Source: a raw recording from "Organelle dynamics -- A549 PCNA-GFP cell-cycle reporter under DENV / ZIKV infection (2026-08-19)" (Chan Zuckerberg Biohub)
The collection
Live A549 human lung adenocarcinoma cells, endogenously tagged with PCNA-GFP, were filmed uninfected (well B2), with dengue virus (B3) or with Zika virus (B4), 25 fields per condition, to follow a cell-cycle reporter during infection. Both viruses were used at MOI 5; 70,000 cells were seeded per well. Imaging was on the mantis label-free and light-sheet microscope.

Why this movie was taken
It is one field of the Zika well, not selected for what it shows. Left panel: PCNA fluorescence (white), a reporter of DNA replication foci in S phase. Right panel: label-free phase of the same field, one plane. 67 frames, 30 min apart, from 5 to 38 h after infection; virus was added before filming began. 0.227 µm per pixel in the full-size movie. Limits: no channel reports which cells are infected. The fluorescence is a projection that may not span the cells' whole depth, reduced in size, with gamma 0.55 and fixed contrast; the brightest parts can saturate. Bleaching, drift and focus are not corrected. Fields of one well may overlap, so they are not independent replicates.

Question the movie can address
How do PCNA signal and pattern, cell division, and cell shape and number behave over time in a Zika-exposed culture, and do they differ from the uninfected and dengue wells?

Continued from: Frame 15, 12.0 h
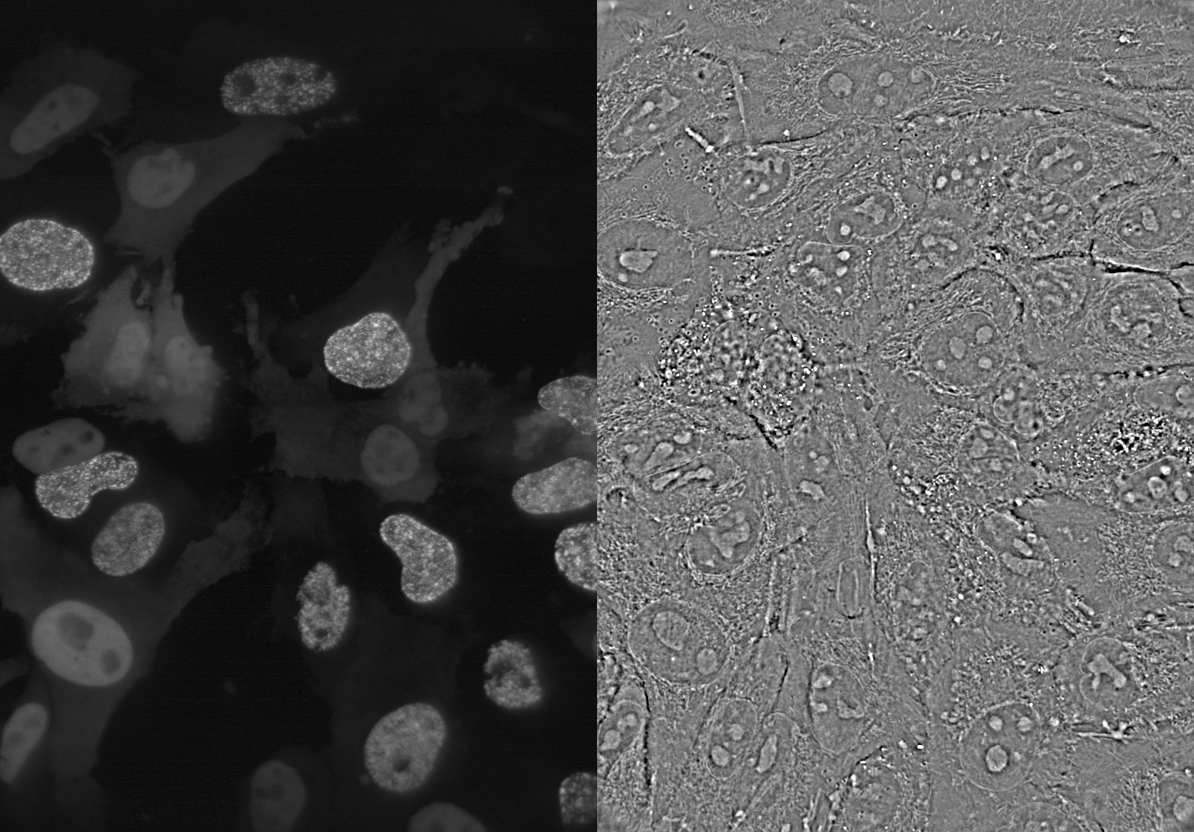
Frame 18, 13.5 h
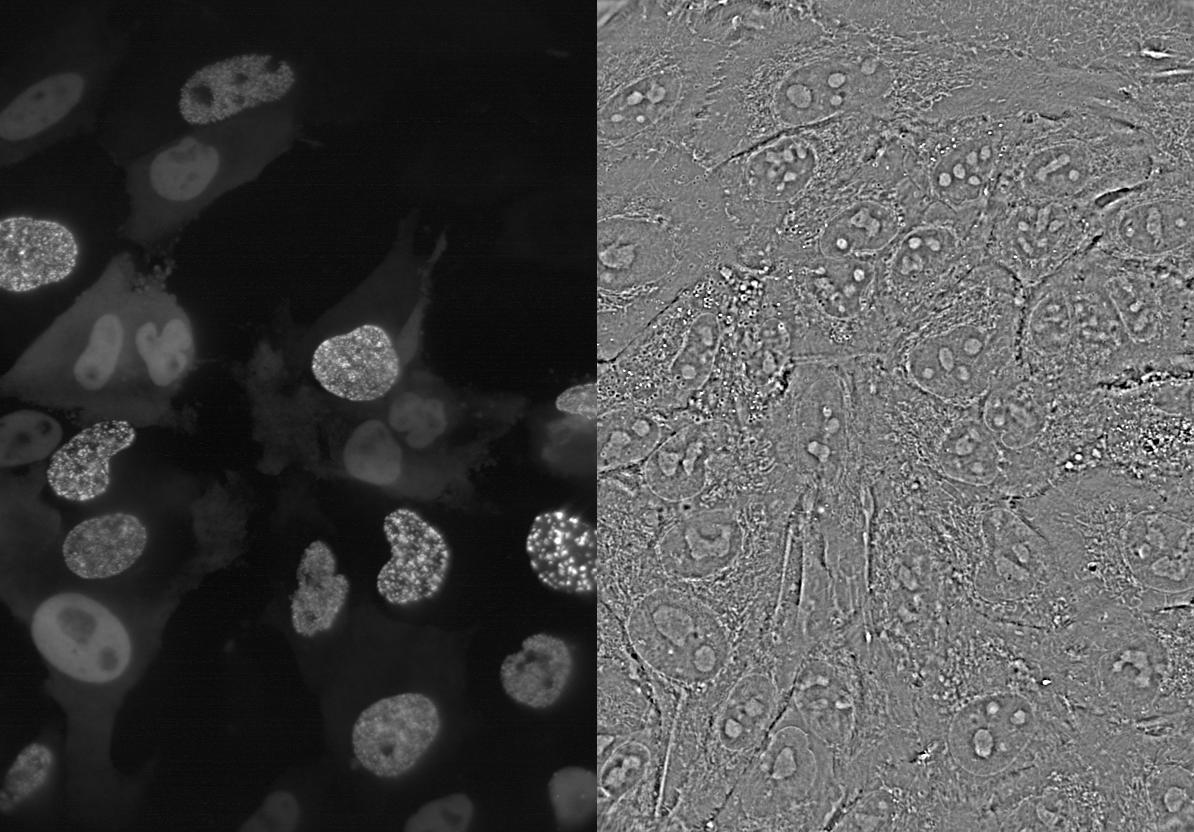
Several cells are advancing through S phase. The kidney-shaped nucleus right of centre has resolved crowded fine foci into larger, separate ones, and the right-edge nucleus has gone further, to a few very bright clusters with little PCNA between them. Clamps are probably shifting to late-replicating heterochromatin. The small bent nucleus at left also coarsens. At the lower-left edge, even PCNA gave way to faint and then distinct foci, so that cell entered S from G1.

The lobed and notched nuclei have expanded while their PCNA became finer and more uniform. That argues further against persistent damage foci; the initial coarseness may partly reflect compact, recently re-formed nuclei.

The most recent daughters have concentrated PCNA in clear nuclei, although one is deeply cleft. In the upper right, a cell without detectable PCNA rounded at 12.5 h with a bar across it, and an extra nucleus lies there by 13.5 h, so it probably divided. Cycling continues, with no widespread cytopathic effect.

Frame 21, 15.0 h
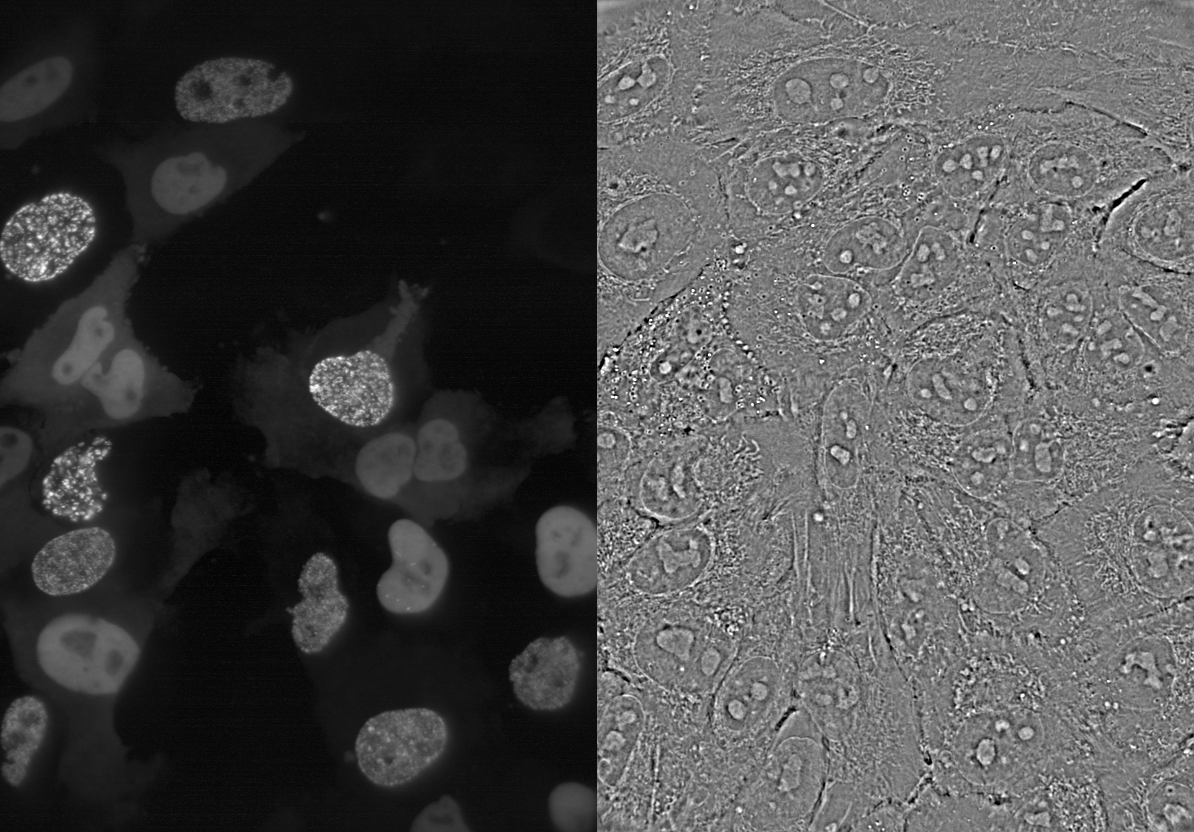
Two cells have left S phase, and the switch is sharp. The right-edge cell's bright late-S clusters gave way to even PCNA by 14 h. The kidney-shaped nucleus right of centre gathered PCNA into its largest, most separated foci at 14.5 h, then held even PCNA with only a few dots by 15 h. Clamps were probably unloaded within one frame interval as the last heterochromatin was copied, putting both cells in early G2. The upper-left-edge nucleus and the small bent one are following, with foci growing larger over darker nucleoplasm, while the lobed and notched nuclei stay finely speckled.

The recent daughters still lack foci, consistent with G1. The formerly multilobed nucleus at centre right now looks rounder and touches its partner, and the deeply cleft nucleus at left has also drawn close to its neighbour. Each pair sits in cytoplasm without a visible partition, so incomplete cytokinesis becomes more plausible, though overlapping sisters would look similar.

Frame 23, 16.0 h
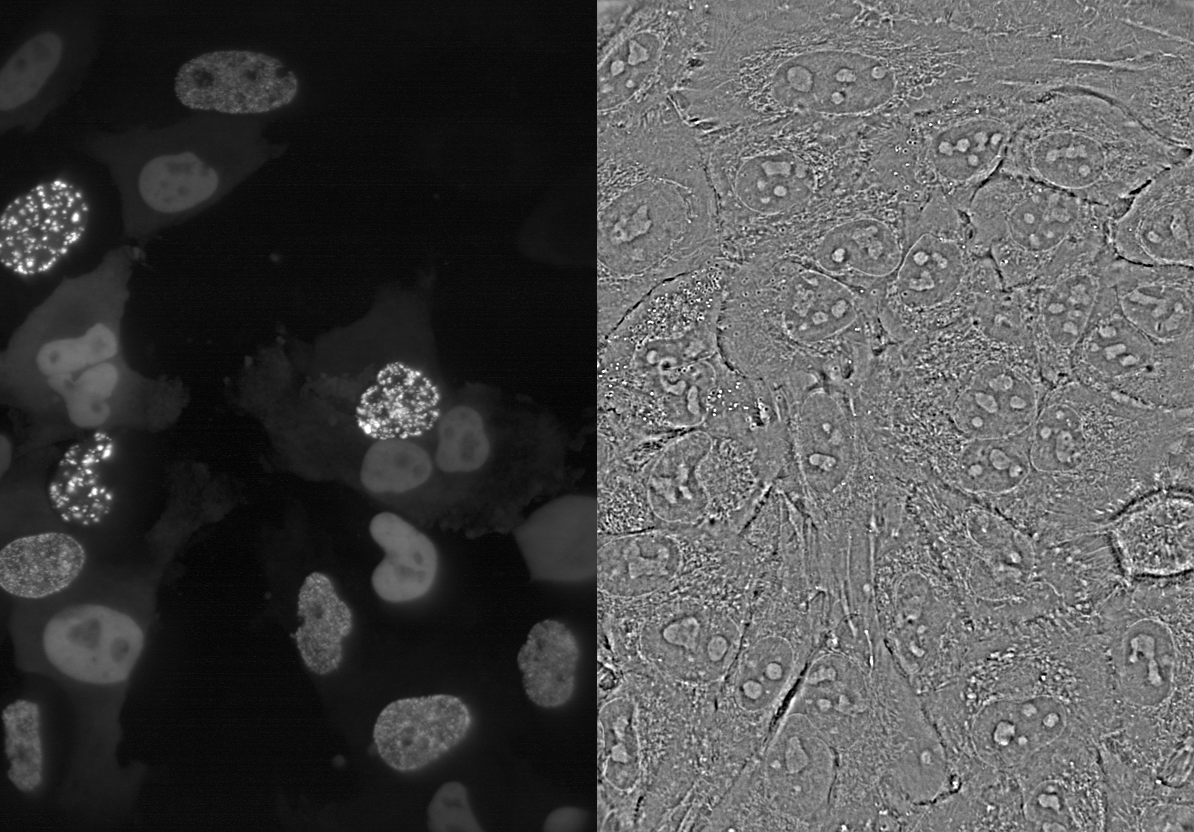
The right-edge cell has moved from G2 into mitosis. Its nucleus was intact at 15.5 h, but by 16 h PCNA fills a contracted cell body held by retraction fibres, so the nuclear envelope has broken down. Its late-S clusters were gone by 14 h, giving a G2 of about 2 h, close to that of earlier cells, with no sign of G2 arrest in it.

The kidney-shaped nucleus lost its last dots by 16 h, supporting completed replication. The upper-left-edge and small bent nuclei now hold fewer, larger foci in dark nucleoplasm, as clamps concentrate on probable late-replicating heterochromatin. The bright central nucleus is coarsening too; it indented at 15.5 h as it moved against the paired daughters.

Those daughter nuclei now show a small gap, which weakens the case from contact but does not exclude shared cytoplasm. The left pair still overlaps, in cytoplasm crowded with refractile granules, possibly lipid droplets or vacuoles; they could reflect stress, but cannot be assigned to Zika.

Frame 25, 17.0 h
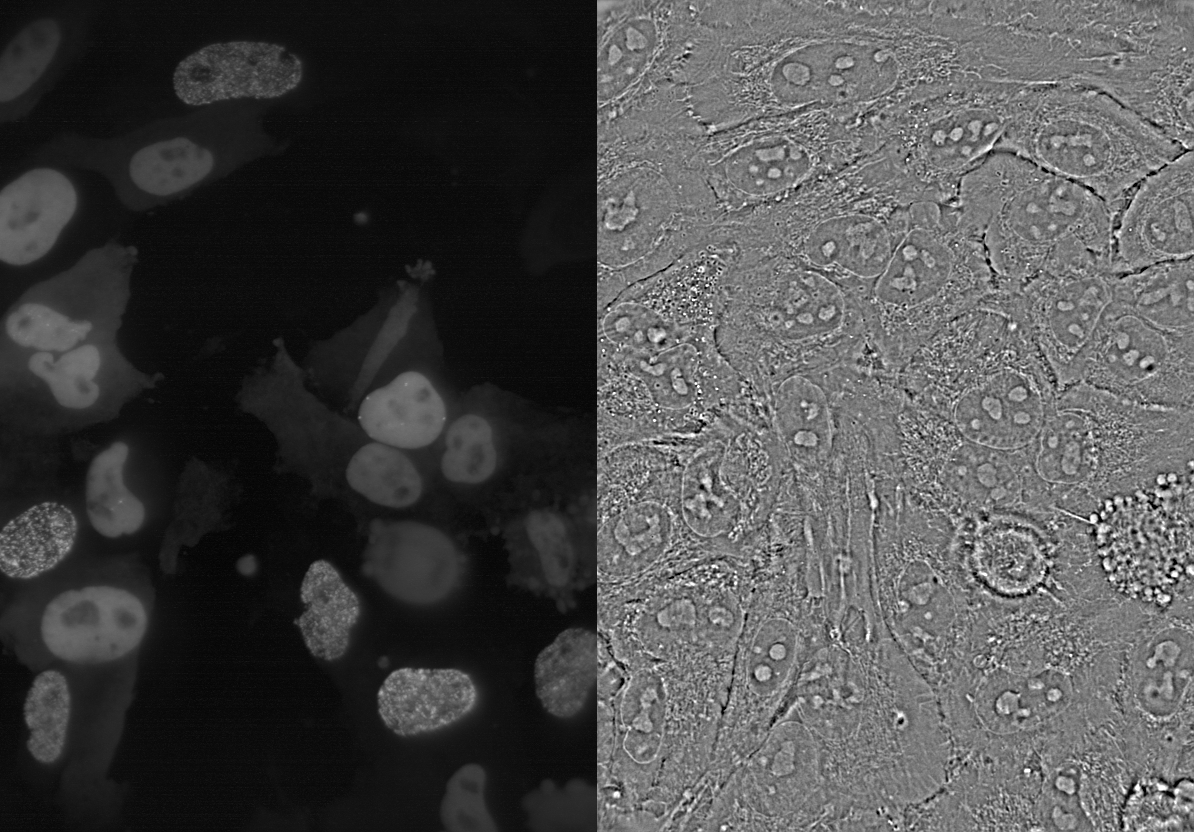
Three cells have finished S phase within this hour. The upper-left-edge and small bent nuclei lost nearly all their bright clusters by 16.5 h, leaving even PCNA with a few dots in the bent one. The central nucleus first resolved its crowded foci into fewer, larger ones, then by 17 h holds even PCNA with a few dots near its rim. Clamps have probably been unloaded as late heterochromatin was copied, so these cells are entering G2.

The kidney-shaped nucleus, intact at 16.5 h, is now a sphere with PCNA released throughout, so this cell reached mitosis about 2 h after completing replication. The right-edge cell is dividing: a heavily blebbing body there has PCNA gathering in an elongated nucleus, favouring a re-forming daughter over apoptosis. A cell at the lower-right edge has also rounded up, probably in mitosis.

In the left pair, the upper nucleus shows faint new speckles, possibly S-phase entry, and the two nuclei now barely touch, so their earlier overlap is weak evidence for failed cytokinesis.

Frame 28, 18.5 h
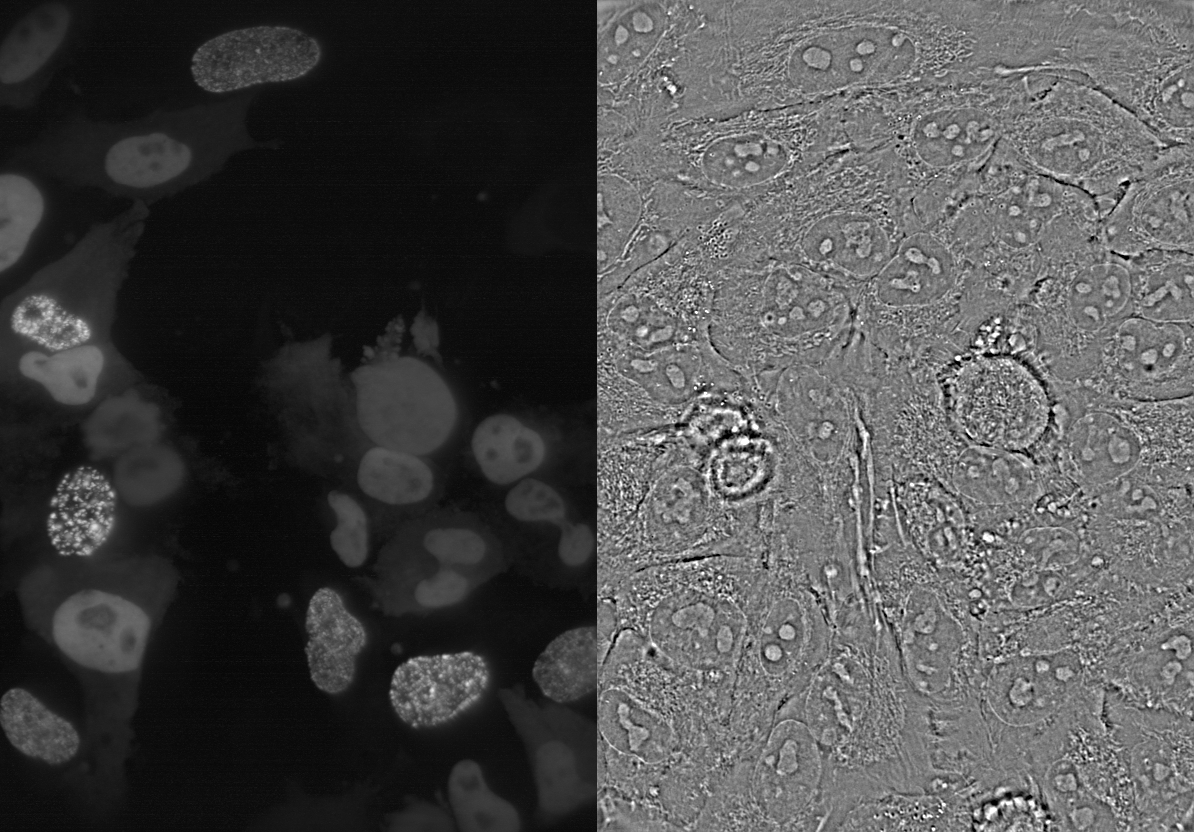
Two of the three cells that finished S phase near 16.5 to 17 h have gone quickly into mitosis, with a G2 of about 1.5 h. The small bent nucleus held even PCNA at 17.5 h, had released it into a sphere by 18 h, and two bodies stand there now, probably daughters. The bright central nucleus lost its last dots by 17.5 h, and its cell is now a sphere filled with released PCNA. The third cell, at the upper-left edge, still holds even PCNA in an intact nucleus, so G2 length varies even between neighbours.

The kidney-shaped cell divided unequally. By 17.5 h a small body had separated from a larger blebbing one, and PCNA now marks one nucleus in the first and two in the second. This suggests tripolar segregation or a fragmented daughter nucleus, though a neighbour's nucleus could have moved in; either error can occur in aneuploid cells without virus.

In the left pair, the upper nucleus entered S, with bright foci from 17.5 h, while the lower keeps even PCNA. Nuclei sharing cytoplasm usually replicate together, so this favours separate sisters over failed cytokinesis.

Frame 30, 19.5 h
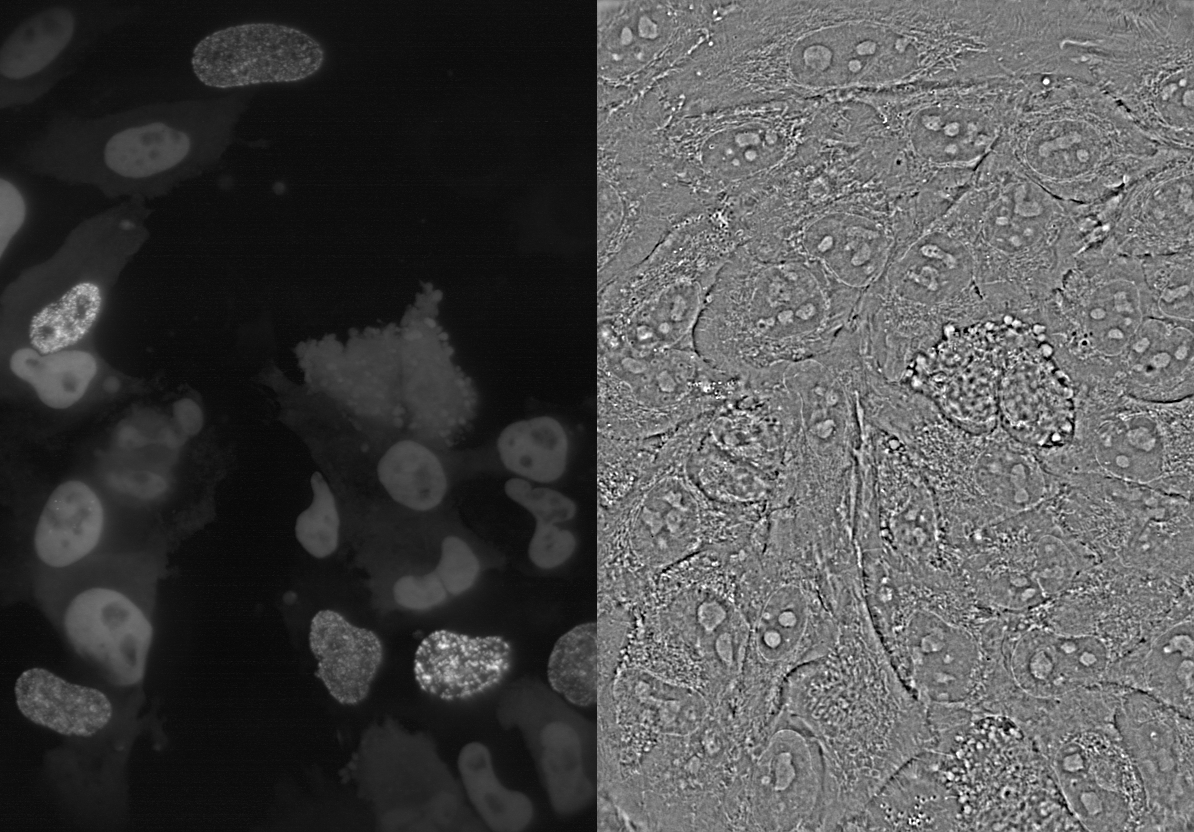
The bright central cell has completed chromosome separation within half an hour of appearing as a sphere. By 19 h it was two bodies, each with a PCNA-poor centre, probably condensed chromatin excluding free clamp. By 19.5 h both are flattening and blebbing, with PCNA still diffuse, so nuclear import has not visibly resumed. The cell at the lower-right edge is also spreading and blebbing with diffuse PCNA, consistent with mitotic exit, though a second daughter is not evident.

Below the left dividing pair, a nucleus passed from crowded foci to fewer, well-separated ones at 19 h, then to nearly even PCNA, so late replication probably finished and G2 began. The small bent cell's daughters are flattening and concentrating PCNA in nuclei. A small PCNA-filled body now lies beside the upper one, perhaps a nuclear fragment or a bleb.

The kidney-shaped cell's paired nuclei now touch, keeping nuclear fragmentation plausible. The left pair remains asynchronous.

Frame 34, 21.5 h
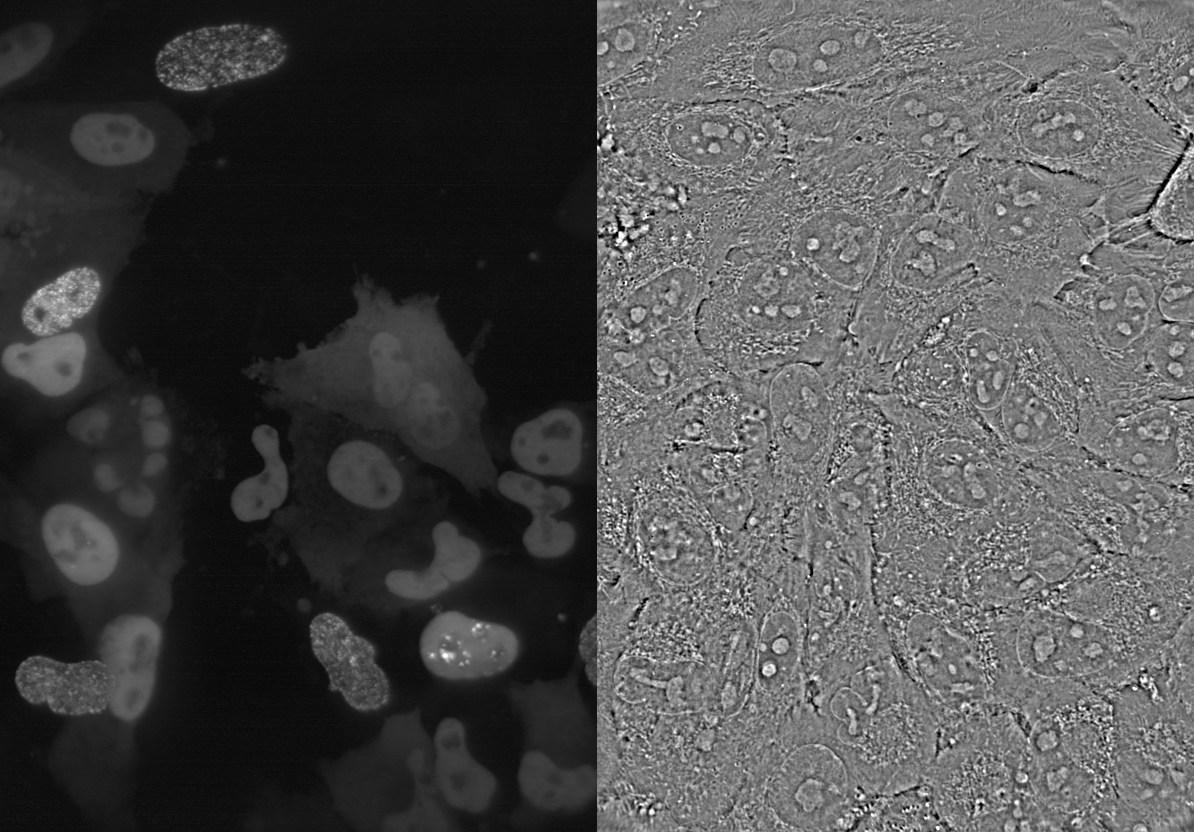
The left dividing cell has rebuilt its chromatin into many small nuclei instead of two. The two bodies of the last note have flattened together, and about six PCNA-positive nuclei lay in a ring by 20 h, still present now. Each has accumulated PCNA, so envelopes have formed and are importing; with the cell flat rather than shrunken, that favours scattered segregation and a cleavage furrow that regressed over apoptosis. No boundary separates the bodies, and the side body was likely a nuclear fragment. One such error in aneuploid cells cannot be blamed on Zika.

The bright central cell finished mitosis more slowly. PCNA became faintly nuclear by 20 to 20.5 h, in two close, indented nuclei within apparently shared cytoplasm, so cytokinesis is uncertain.

The lower-right S-phase nucleus consolidated its foci by 21 h, then lost most, ending an S phase that began near 9 h, about 12 h in all. At the left edge, the cell that finished replication near 16.5 h lost its nucleus by 21 h and now blebs with diffuse PCNA, fitting mitosis after a G2 of about 4.5 h, longer than in its neighbours. At 20 h an untagged cell near the lower edge stood in anaphase, with two separate chromosome bars, so ordinary division continues beside the faulty one.

